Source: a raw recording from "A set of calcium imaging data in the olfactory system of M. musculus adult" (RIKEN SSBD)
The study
The authors use in vivo two-photon GCaMP imaging in adult mice to compare activity during nasal airflow and during odors at several dilutions, in sensory neuron cell bodies, their axon terminals in glomeruli, and mitral/tufted cells.

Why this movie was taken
It is one of many trials, here with increased nasal airflow (rates unknown); a companion trial uses amyl acetate. It shows olfactory bulb glomeruli; that the signal is from mitral/tufted dendrites is inferred. GCaMP variant and mouse genotype are not stated. Artificial sniffing is about one cycle per 0.6 s (inferred). Both panels show the same 445 x 24 µm strip, 0.66 µm per pixel, enlarged 3x. Top: gray fluorescence, lightly smoothed. Bottom: dF/F against the mean of 36-41 s, 4 µm blur: black no change, red +30%, yellow +80%, white +150% or more, blue -25%, cyan -50%. 262 frames, 0.107 s apart, each the mean of 3 scans, cover 36.0-63.9 s of a 70 s recording. Stimulus times are not recorded; onset near 43 s is inferred from other trials in the series, offset unknown. No motion or bleaching correction, so shifts or drift can mimic change; detector offset is not subtracted. The trial was not selected and may be uneventful.

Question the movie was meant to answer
Does calcium signal in this strip change when nasal airflow is increased, and if so where, when and in which direction?

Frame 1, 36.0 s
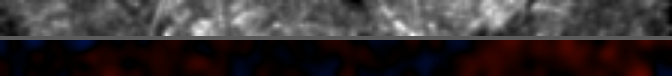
In the olfactory bulb, sensory neurons expressing the same receptor converge on shared glomeruli, where their axons release glutamate onto the apical tufts of mitral and tufted cells. Local periglomerular and short-axon cells inhibit both sides of that synapse, so input can raise or lower output. GCaMP here probably reports calcium in mitral/tufted dendrites, entering through voltage-gated channels and NMDA receptors, so it follows their activity indirectly and with a lag. From other work, many sensory neurons also respond to the mechanical force of air. Raising nasal airflow without added odor therefore tests whether flow alone drives, or suppresses, particular glomeruli.

At present the tissue is in its baseline state, presumably under regular artificial sniffing. Dense neuropil fills most of the strip, with brighter patches and oblique threads that are probably dendrites, separated by dim gaps; glomerular borders cannot be drawn securely in so narrow a strip. Activity sits close to its own 36-41 s mean nearly everywhere. One broad stretch is weakly elevated, well under 30%, and scattered spots are slightly below the mean. This could be spontaneous or sniff-locked dendritic activity, noise, or slight brain movement; a single frame cannot separate them.

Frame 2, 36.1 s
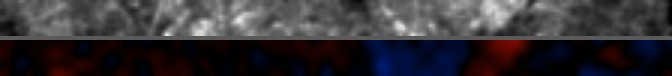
The baseline is not steady from one tenth of a second to the next, well before the inferred increase in airflow. A stretch of neuropil about 65 µm wide, within the size range of a mouse glomerulus (median effective diameter about 78 µm [PMC12686850]), falls to about 6% below its mean. The bright patch beside it stays slightly raised, about 5% on average and near 15% at its brightest, while most of the broad weak elevation beyond that patch has already gone.

If this is neural, neighboring glomeruli may be at different phases of the sniff cycle, with dendritic calcium falling in one while it stays up in the next. The drop is small enough to be ordinary clearance of calcium after an earlier rise, but a small focal shift of the brain with pulse or breathing could also do it. The brightest dendritic spots dim or hold without moving sideways, which does not exclude a shift in depth. Only recurrence at the sniff rhythm would favor activity; for now this sets the background variability that an airflow response must exceed.

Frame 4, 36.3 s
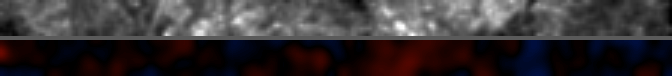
The neuropil stretch that had dipped rebounds as a unit: it stays about 6% below its mean at 36.2 s, then within about 0.1 s rises to about 5% above it, a swing of roughly 11%. The rise stops near the dim gap on one side and fades into the bright patch on the other, while that patch falls back to baseline.

A shared rise across a glomerulus-sized territory is what would be expected if mitral/tufted tufts there receive common sensory input, with an inhalation-driven burst letting calcium into many dendrites together. GCaMP can rise this quickly, so the upswing fits neural activity. The bright dendritic spots brighten in place, arguing against sideways movement but not a shift in depth. One reversal does not establish a sniff rhythm. Elsewhere the changes are small and patchy, and this is still baseline, before the inferred airflow increase.

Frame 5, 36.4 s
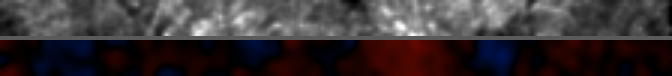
Calcium keeps building in the same glomerulus-sized stretch of neuropil. For a second frame in a row its elevation strengthens and evens out, to roughly 7-9% above its mean across about 55-60 µm, ending at the dim gap on one side. The bright patch on the other side falls about 4% below its mean, most clearly over some 25 µm.

This reverses the pairing at 36.1 s, when the stretch was low and the patch high. About 0.3 s separates the two states, close to half the inferred sniff cycle. The mitral/tufted tufts of two neighboring glomeruli may therefore be peaking at different sniff phases, through differently timed sensory input or local inhibition. The two-frame build-up suits summing dendritic calcium better than single-frame noise, but breathing-linked movement in depth could also produce opposite changes. One half-cycle cannot decide between them. Small dips elsewhere are no larger than the baseline flicker, and the inferred airflow increase is still seconds away.

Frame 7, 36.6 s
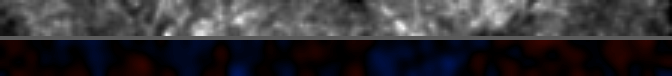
The glomerulus-sized stretch of neuropil completes a swing: its calcium signal falls back toward the mean at 36.5 s and to about 3% below it, up to 6% in places, by 36.6 s. It is thus below its mean again about 0.5 s after the previous low, near the inferred sniff cycle. The dimmer neuropil beyond the bright patch peaks about 5% up at 36.5 s, one frame after the stretch peaked, and partly subsides by 36.6 s, resembling its brief elevation at 36.0 s just before the earlier dip.

This near-repeat is the first hint of recurrence, as expected if mitral/tufted tufts receive rhythmic input at different phases. It remains a single repeat. Breathing, or a heartbeat undersampled at this frame rate, could produce similar cycling through depth shifts. The bright patch shows no clear opposite rise this time, which weakens the alternating-neighbors reading at 36.4 s. Baseline swings of 10-15% can evidently occur without the inferred airflow increase.

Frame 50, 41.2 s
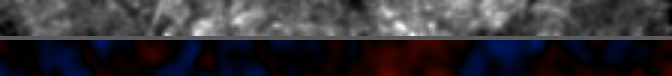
The baseline rhythm proves steady. From 36.7 to 41.2 s the glomerulus-sized stretch repeats one cycle every 0.60 s without a miss, from about 8% below its mean to about 8% above, matching the inferred sniff rate. Its mitral/tufted tufts therefore probably receive a burst with each inhalation even without added odor, as sniff-locked sensory and output neurons do elsewhere [PMC7378796]. Sideways movement is only a few tenths of a micrometer, too little to create a swing this size, though movement in depth is not excluded.

The dimmer neuropil beyond the bright patch follows the same rhythm at smaller size, consistently about 0.1 s later. That corrects the alternating-neighbors idea at 36.4 s: a fixed delay fits better than opposition, and later input or slower calcium handling could cause it.

The bright patch follows the sniff rhythm only loosely. It wanders more slowly, sinking to about 14% below its mean near 38.6 s and rising to almost 20% above at 39.7 s, so changes of that size there arise spontaneously. Neuropil across the dim gap varies weakly. An airflow response must alter the rhythm's size, timing or mean level.

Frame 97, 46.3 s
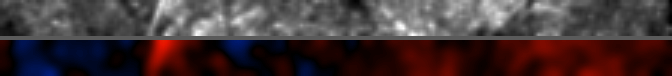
Calcium rises across much of the strip from about 43.5 s, close to the inferred airflow increase, so stronger flow probably drives several glomerular territories at once. The glomerulus-sized stretch jumps from just below its mean to 25% above within about 0.2 s and peaks near 28% on the next cycle. The dimmer neuropil beyond the patch follows about 0.1 s later, reaching 16%.

The largest change is at the far end across the dim gap: about 90 µm of previously quiet neuropil rises to nearly 30%, over 50% locally, by 43.9-44.1 s, and is back at baseline by about 45.2 s although the stretch keeps responding. So brief a burst suits rapid sensory adaptation or feedforward inhibition. The same burst occurs, larger, in the companion amyl acetate trial, so it is not specific to stronger flow. In that trial the stretch and the dimmer neuropil show no comparable rise.

By 45-46 s the stretch cycles between about its mean and 19% above. The probable dendritic thread stays 8-18% raised. The bright patch falls to 17% below its mean near 42.2 s, then reaches 28-29% at 43.7 and 45.6 s and drops to about 4% by 46.3 s; its earlier wandering makes it a less certain responder.

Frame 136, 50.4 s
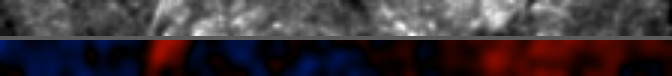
The response settles into a sustained state in which the whole sniff cycle of the glomerulus-sized stretch rides at a higher calcium level. Cycles from 46.4 to 50.4 s peak at about 14-18% and bottom out at 0 to 3% below the mean, against roughly plus and minus 8% at baseline. The swing is only slightly larger than before and its 0.6 s period is unchanged, so the main effect is a raised floor: more drive per inhalation with calcium not fully cleared in between, or an added tonic depolarization.

The dimmer neuropil beyond the patch does the same, averaging about 5% up and still lagging by about 0.1 s, including at 50.2-50.3 s. The bright patch stays mostly raised, with a broad rise to 27% around 47.3-48.1 s and another to 23% at 49.1 s that do not follow single sniffs. Its tufts may receive different input, though its slow wandering preceded the airflow.

The probable dendritic thread is up to 18% high at 47.4 s, near 2-5% by 49.3 s, and about 12% at 50.4 s. The far end stays about 3-5% low without a second burst; weak inhibition, adaptation or slow drift could each explain that.

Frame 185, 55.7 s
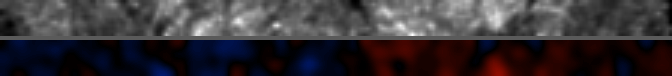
The stretch holds its raised rhythm for most of this interval, so its flow drive adapts only partly. From 50.5 to 55.0 s every cycle still peaks 14-17% above the mean, with troughs 1-6% below it. Only the last peak, about 8% at 55.6 s, is back in the baseline range, the first sign that the drive may be ending; without a recorded offset that remains an inference. The dimmer neuropil beyond the patch also cycles above its mean, peaking near 10% at about 53.3 s, then weakens from about 54.5 s.

The bright patch loses its elevation by about 51 s, while the stretch is still raised, and sinks to about 14% below its mean near 54.3 and 54.8 s before a brief return to 7% at 55.2 s. Its tufts are therefore not simply following the same drive; a change in inhibition, spontaneous activity or movement in depth could explain it.

The probable dendritic thread is still up about 13% at 51.0 s but drifts to about 5% below by 55.3 s. Neuropil at the far end remains about 3% low, which drift or bleaching could explain as well as inhibition.

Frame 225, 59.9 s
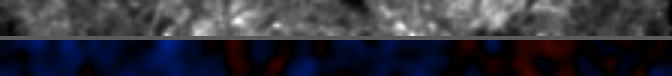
The drive on the glomerulus-sized stretch stops abruptly and leaves it below baseline. Between 55.6 and 56.2 s, about one sniff cycle, its peaks drop from 8% above the mean to about the mean; by 57-58 s it cycles between about 3-5% and 15-16% below it, with a somewhat smaller swing. The 0.6 s rhythm continues, so inhalation input persists. This is probably the end of the airflow increase about 12 s after it began, followed by adapted input or inhibition outlasting the drive. Bleaching could not produce so sudden a step, and sideways movement is too small, but a shift in depth remains possible. The undershoot eases slightly by 59.9 s, when the peak again reaches the mean.

The dimmer neuropil beyond the patch returns only to about its mean and still peaks about 0.1 s after the stretch. The bright patch is mostly 5-12% low.

Across the dim gap, the probable dendritic thread falls 6-10% below its mean. A different bright structure, about 50 µm from it toward the gap, becomes about 5% raised from 56.3 s and stays so through each cycle, with a smaller spot beside it. Cells responding to stimulus offset are known near glomeruli [PMC3578271], but a slight tissue shift is as likely.

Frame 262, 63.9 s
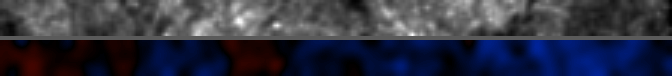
Rhythmic input still reaches the mitral/tufted tufts as the record ends, and nothing excited remains of the airflow response in the stretch. Its swing is close to baseline size and its mean has partly recovered, from about 9% low near 57 s to about 4-5% low after 60 s, with peaks near the mean. The last full cycle climbs from about 13% below at 63.2 s to the mean at 63.4-63.5 s and is low again by 63.8 s. Partial recovery with the rhythm intact fits a fading after-effect of the drive better than steady bleaching.

The dimmer neuropil beyond the patch still peaks about 0.1 s later but has slowly declined, averaging about 4% low and 10% low in the last frame. The bright patch falls to 13-18% below its mean from about 62.0 to 63.6 s, then partly recovers; so prolonged a dimming suits inhibition, reduced input or slow movement in depth rather than a single sniff.

Neuropil at the far end is back at its mean or a few percent above. The probable dendritic thread remains about 5-10% low, while the separate bright structure nearer the gap stays weakly high.

Overall, stronger airflow probably raised calcium in the stretch and the dimmer neuropil from about 43.5 to 55.6 s; one trial cannot show how reliable that is.

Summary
Sensory axons excite mitral/tufted tufts within glomeruli, while local interneurons restrain them. The GCaMP signal, probably from those tufts, reports the resulting calcium with a lag. At baseline, a stretch of neuropil about 60 µm wide rose and fell by about 8% either side of its mean every 0.60 s, matching the inferred sniff rate, and this rhythm never stopped. It probably reflects an input burst with each inhalation; sniff-locked activity without odor is known in both sensory and output neurons [PMC7378796].

At about 43.5 s much of the strip brightened. The stretch reached 25-28%, then cycled around a raised mean of about 6-9% until about 55 s. The dimmer neuropil beyond the bright patch rose more weakly, always about 0.1 s later. The far end across the dim gap fired a single burst, nearly 30% on average and over 50% locally, gone by about 45.2 s. A probable dendritic thread stayed raised for several seconds.

Between 55.6 and 56.2 s the stretch dropped to a mean of 6-9% below baseline, then partly recovered. The bright patch was mostly raised from 43 to 51 s, but it wandered slowly throughout.

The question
Yes, probably. Calcium increased from about 43.5 s, most clearly as a raised mean level of the sniff rhythm in the stretch, and ended near 55.6 s with a drop below baseline. The swing itself grew only from about 16% to 18% after a larger start (21%). The dimmer neuropil also increased. In the companion amyl acetate trial on the same strip, a different territory responded over the same period, between the dim gap and the thread, while the stretch kept its rhythm with no comparable rise and the dimmer neuropil went slightly down. This supports both the timing and a specific effect of airflow. The far-end burst occurred in both trials, larger with odor, so it cannot be credited to stronger flow alone. The patch is uncertain, because it rose to nearly 20% spontaneously at 39.7 s and wandered in both trials.

Sideways movement stayed under about 0.5 µm, too little to explain the stretch, and bleaching cannot produce abrupt steps up and down. Movement in depth, unrecorded stimulus times and a single trial remain limits. In rats, raising deodorized flow above its basal rate did not significantly raise the mean firing of mitral/tufted cells [PMC3027679], so a response confined to some glomeruli is plausible.

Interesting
1. Territories adapt very differently: the far end was silent within about 1.5 s, while the stretch responded for about 12 s with only partial decline. Fast-adapting receptors or strong feedforward inhibition could explain the far end; so could a brief pressure or odor pulse common to both trials. Confidence is high that the difference is real in this trial, low about its cause. Repeated trials with recorded valve times and an unchanged-flow control would test it.

2. The dimmer neuropil lagged the stretch by about 0.1 s before, during and after the airflow. Tufted and mitral cells lock to different sniff phases [PMC7378796], so a different cell mix, later input or slower calcium handling could cause this. Confidence in the lag is high, in its cause low. Cell-type-specific labeling and faster imaging would separate these.

3. The stretch fell below baseline right after the drive ended, and the odor-driven territory did likewise in the companion trial. Inhibition or adapted input outlasting the drive is likely; a tissue shift is less so. Confidence is moderate. Recorded offset times, simultaneous imaging of sensory axons and local blockade of GABA receptors would test it.

